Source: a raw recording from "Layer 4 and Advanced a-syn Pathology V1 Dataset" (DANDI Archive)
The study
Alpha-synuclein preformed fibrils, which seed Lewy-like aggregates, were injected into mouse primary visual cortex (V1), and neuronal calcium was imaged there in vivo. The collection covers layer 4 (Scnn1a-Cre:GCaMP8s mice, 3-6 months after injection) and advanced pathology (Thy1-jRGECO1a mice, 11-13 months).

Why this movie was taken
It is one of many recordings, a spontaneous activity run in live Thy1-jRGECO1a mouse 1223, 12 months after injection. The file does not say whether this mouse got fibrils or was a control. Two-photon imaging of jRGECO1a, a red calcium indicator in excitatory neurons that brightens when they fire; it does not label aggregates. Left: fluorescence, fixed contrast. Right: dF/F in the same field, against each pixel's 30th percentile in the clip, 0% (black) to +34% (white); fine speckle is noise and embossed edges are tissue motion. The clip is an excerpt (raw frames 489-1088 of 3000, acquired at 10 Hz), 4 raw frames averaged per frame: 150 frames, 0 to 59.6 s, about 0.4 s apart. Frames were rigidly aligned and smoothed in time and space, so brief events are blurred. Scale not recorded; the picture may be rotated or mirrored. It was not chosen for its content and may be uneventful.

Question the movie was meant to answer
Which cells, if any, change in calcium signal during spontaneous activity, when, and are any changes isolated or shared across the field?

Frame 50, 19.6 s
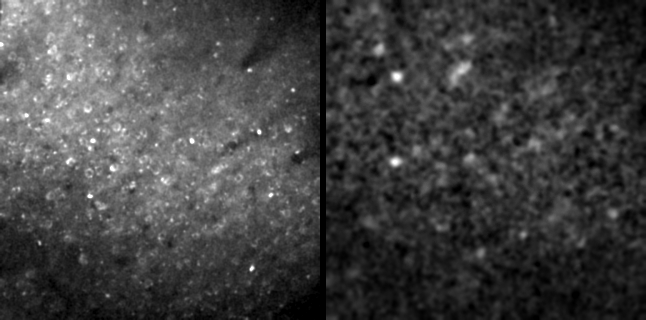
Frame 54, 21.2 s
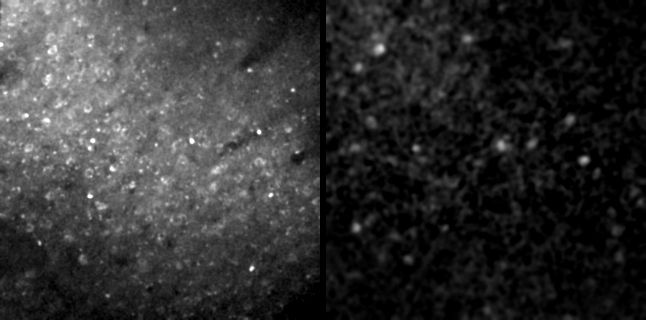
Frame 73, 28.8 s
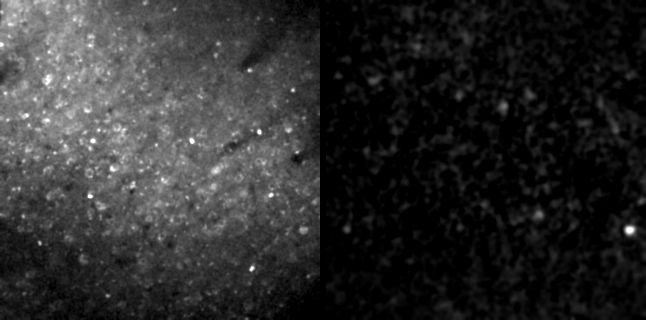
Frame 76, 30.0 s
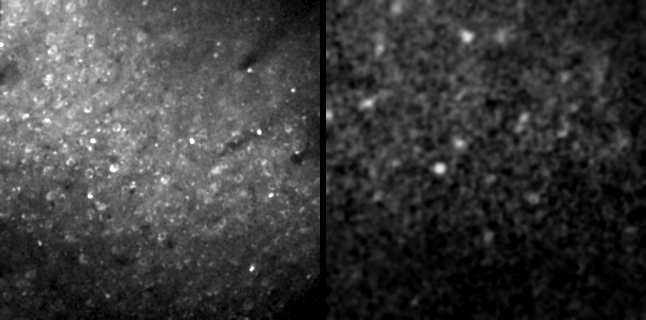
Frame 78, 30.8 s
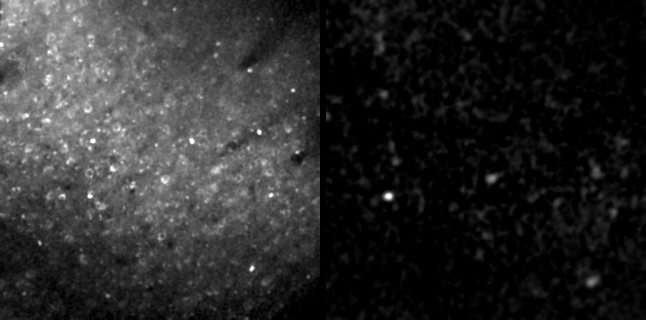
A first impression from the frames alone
The elongated patch at 19.6 s lies on the track of the putative dendrite seen at 31.6-32.0 s, with its soma quiet. Seen: at 31.6-32.0 s a thin process extends obliquely from a soma at the display maximum. At 19.6 s, and faintly at 20.4 s, an elongated patch with similar tilt brightens at nearly the same place relative to the field, while the soma position is not bright. The notes describe both but do not link them. Inference: if it is the same branch, it carried calcium without a somatic burst, as a local dendritic spike or synaptic input would, or as backpropagation diluted in the soma might. Local dendritic calcium events are established in cortical pyramidal cells. Adjoining somata or a crossing neurite remain plausible.

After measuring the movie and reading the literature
Streak without its cell body lighting: branch unproven
A short oblique streak in mouse visual cortex brightened once for about a second while a nearby nerve cell body stayed dark, but it matches that cell's branch only partly, so it may well belong to another neuron.

The claim that the streak is this neuron's own branch rests on one event, and the tests that I could run split for and against it. The decisive ones (depth stack, traced anatomy, all 3000 raw frames) cannot be run here.

What is seen: at 19.2-20.4 s an oblique streak brightens to 0.145 above its neuropil, 7.9 SD. The cell body at (117,87) stays flat, although it lights to 0.50 at frame 81 and scaling that event predicts 0.54. The first reader was right on both points. Motion predicts at most 0.014.

What is only partly supported: that it lies on the cell's process. The tracks coincide near the cell; farther out the process runs flat while the streak climbs over a dark oval. That divergence is suggestive only (+0.063 and -0.041, SD 0.031). The footprint does rise during the cell's burst, above all 32 rotated areas, but frames outside that burst's peak match the streak's pattern as well or better.

Over time, the near segment follows the cell body in this clip (r 0.46 with large events removed, rotated maximum 0.18); the distal area does not (0.02), and in the grating run of the same field the near segment does not (0.08). Counted at 3.5 SD over both clips, the near segment has three events, two with the cell body and one without; it joins two of six cell-body events. A random streak here would point at an active spot in 5-14% of cases, and the clip has ten elongated events, so alignment alone is weak evidence.

My inference is another structure, a dim neuron or crossing neurite overlapping the process (about 60%). It too is not demonstrated: the rise over the oval is filled, its brightest parts lie elsewhere, and no such neuron was seen alone. Same-branch activity stays open at 20%, neighbouring somata at 15%. Mechanism is untested.

Processing limits: projection of unresolved depths into one optical plane, and spatial smoothing, could merge separate cells into one streak. Four-frame averaging and 1-2-1 time smoothing could make sequential events look simultaneous and hide a very brief cell-body rise; they cannot easily hide one of the expected size, since smoothing acts on both alike. The clip is 600 of 3000 frames, so rates are not known.

The record has no paper and searches found none. In V1, 1.4% of tuft events lacked a somatic partner, with a warning that overlapping dendrites imitate local events (PMC6974354). Nothing here is established as new, and no link to fibrils can be drawn.

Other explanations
(1) Same branch active without its soma, about 20%; 1 of 3 near-segment events. FOR: near-segment overlap; near-soma correlation 0.47, and 0.46 with the three largest event windows removed, rotated maximum 0.23 and 0.18 (32 areas); near and distal parts rise and fall together in frames 49-51. AGAINST: no such coupling in the grating run (0.08; 8 of 32 rotated areas as high); near segment joins only 2 of 6 soma events, though small ones could be below noise; greater width; distal divergence; one event. Mechanism untested: at 0.4 s a local spike and synaptic input cannot be separated; backpropagation is disfavoured by the flat soma. (2) Several adjoining somata together, about 15%. FOR: spots at (140,74) and (145,67) fire separately at frames 20 and 120 and together in the grating run. AGAINST: at frame 50 they are at 0.05 and 0.04 while the rest of the footprint is 0.14 (9 SD); no spot is known for the near end. (3) Motion, focus or display artefact, about 5%: tested and disfavoured; the background rises 9-11% at frames 50-51 and 80-81 but was subtracted.

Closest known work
Nearest: PMC6974354 (opened): V1 layer 5 neurons, soma and apical dendrite imaged; 1.4% of tuft events lacked a somatic event, 3% were branch-specific within the tuft, and it warns that overlapping dendrites and motion mimic local events. It also quotes another V1 study with 83.9% of dendritic rises paired. Same: dendritic event with or without soma in V1. Differs: sparse label, reconstructed neurons, GCaMP6, apical trunk and tuft, no fibrils. Left as new here: nothing established; at most one unproven example with another indicator and setting. 
Also opened: PMC6821494, motor cortex, most dendritic transients global, some independent; PMC6664352, review, apparent branch-specific signals may be partly sampled global events; PMC5686812, abnormal dendritic calcium in an amyloid mouse; PMC8643497, fibril-seeded mice, somatosensory cell activity and synchrony; PMC6181368, the jRGECO1a lines, population imaging. PMC4476301 was not available.

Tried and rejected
Motion and defocus as the cause: disfavoured. Two known neighbouring spots as the sum: insufficient. Whole-pattern correlation as proof of identity: rejected, frames 26-28 match as well or better. Whole-footprint soma coupling outside the two events (r 0.32, above all 32 rotated areas): carried by the near and, weakly, mid segments, not the distal one. Repeat in the grating run: no clean soma-silent near-segment event. Ring-shaped soma at the dark oval: not shown. Alignment with the active soma as proof: rejected, chance 5-14% per streak.

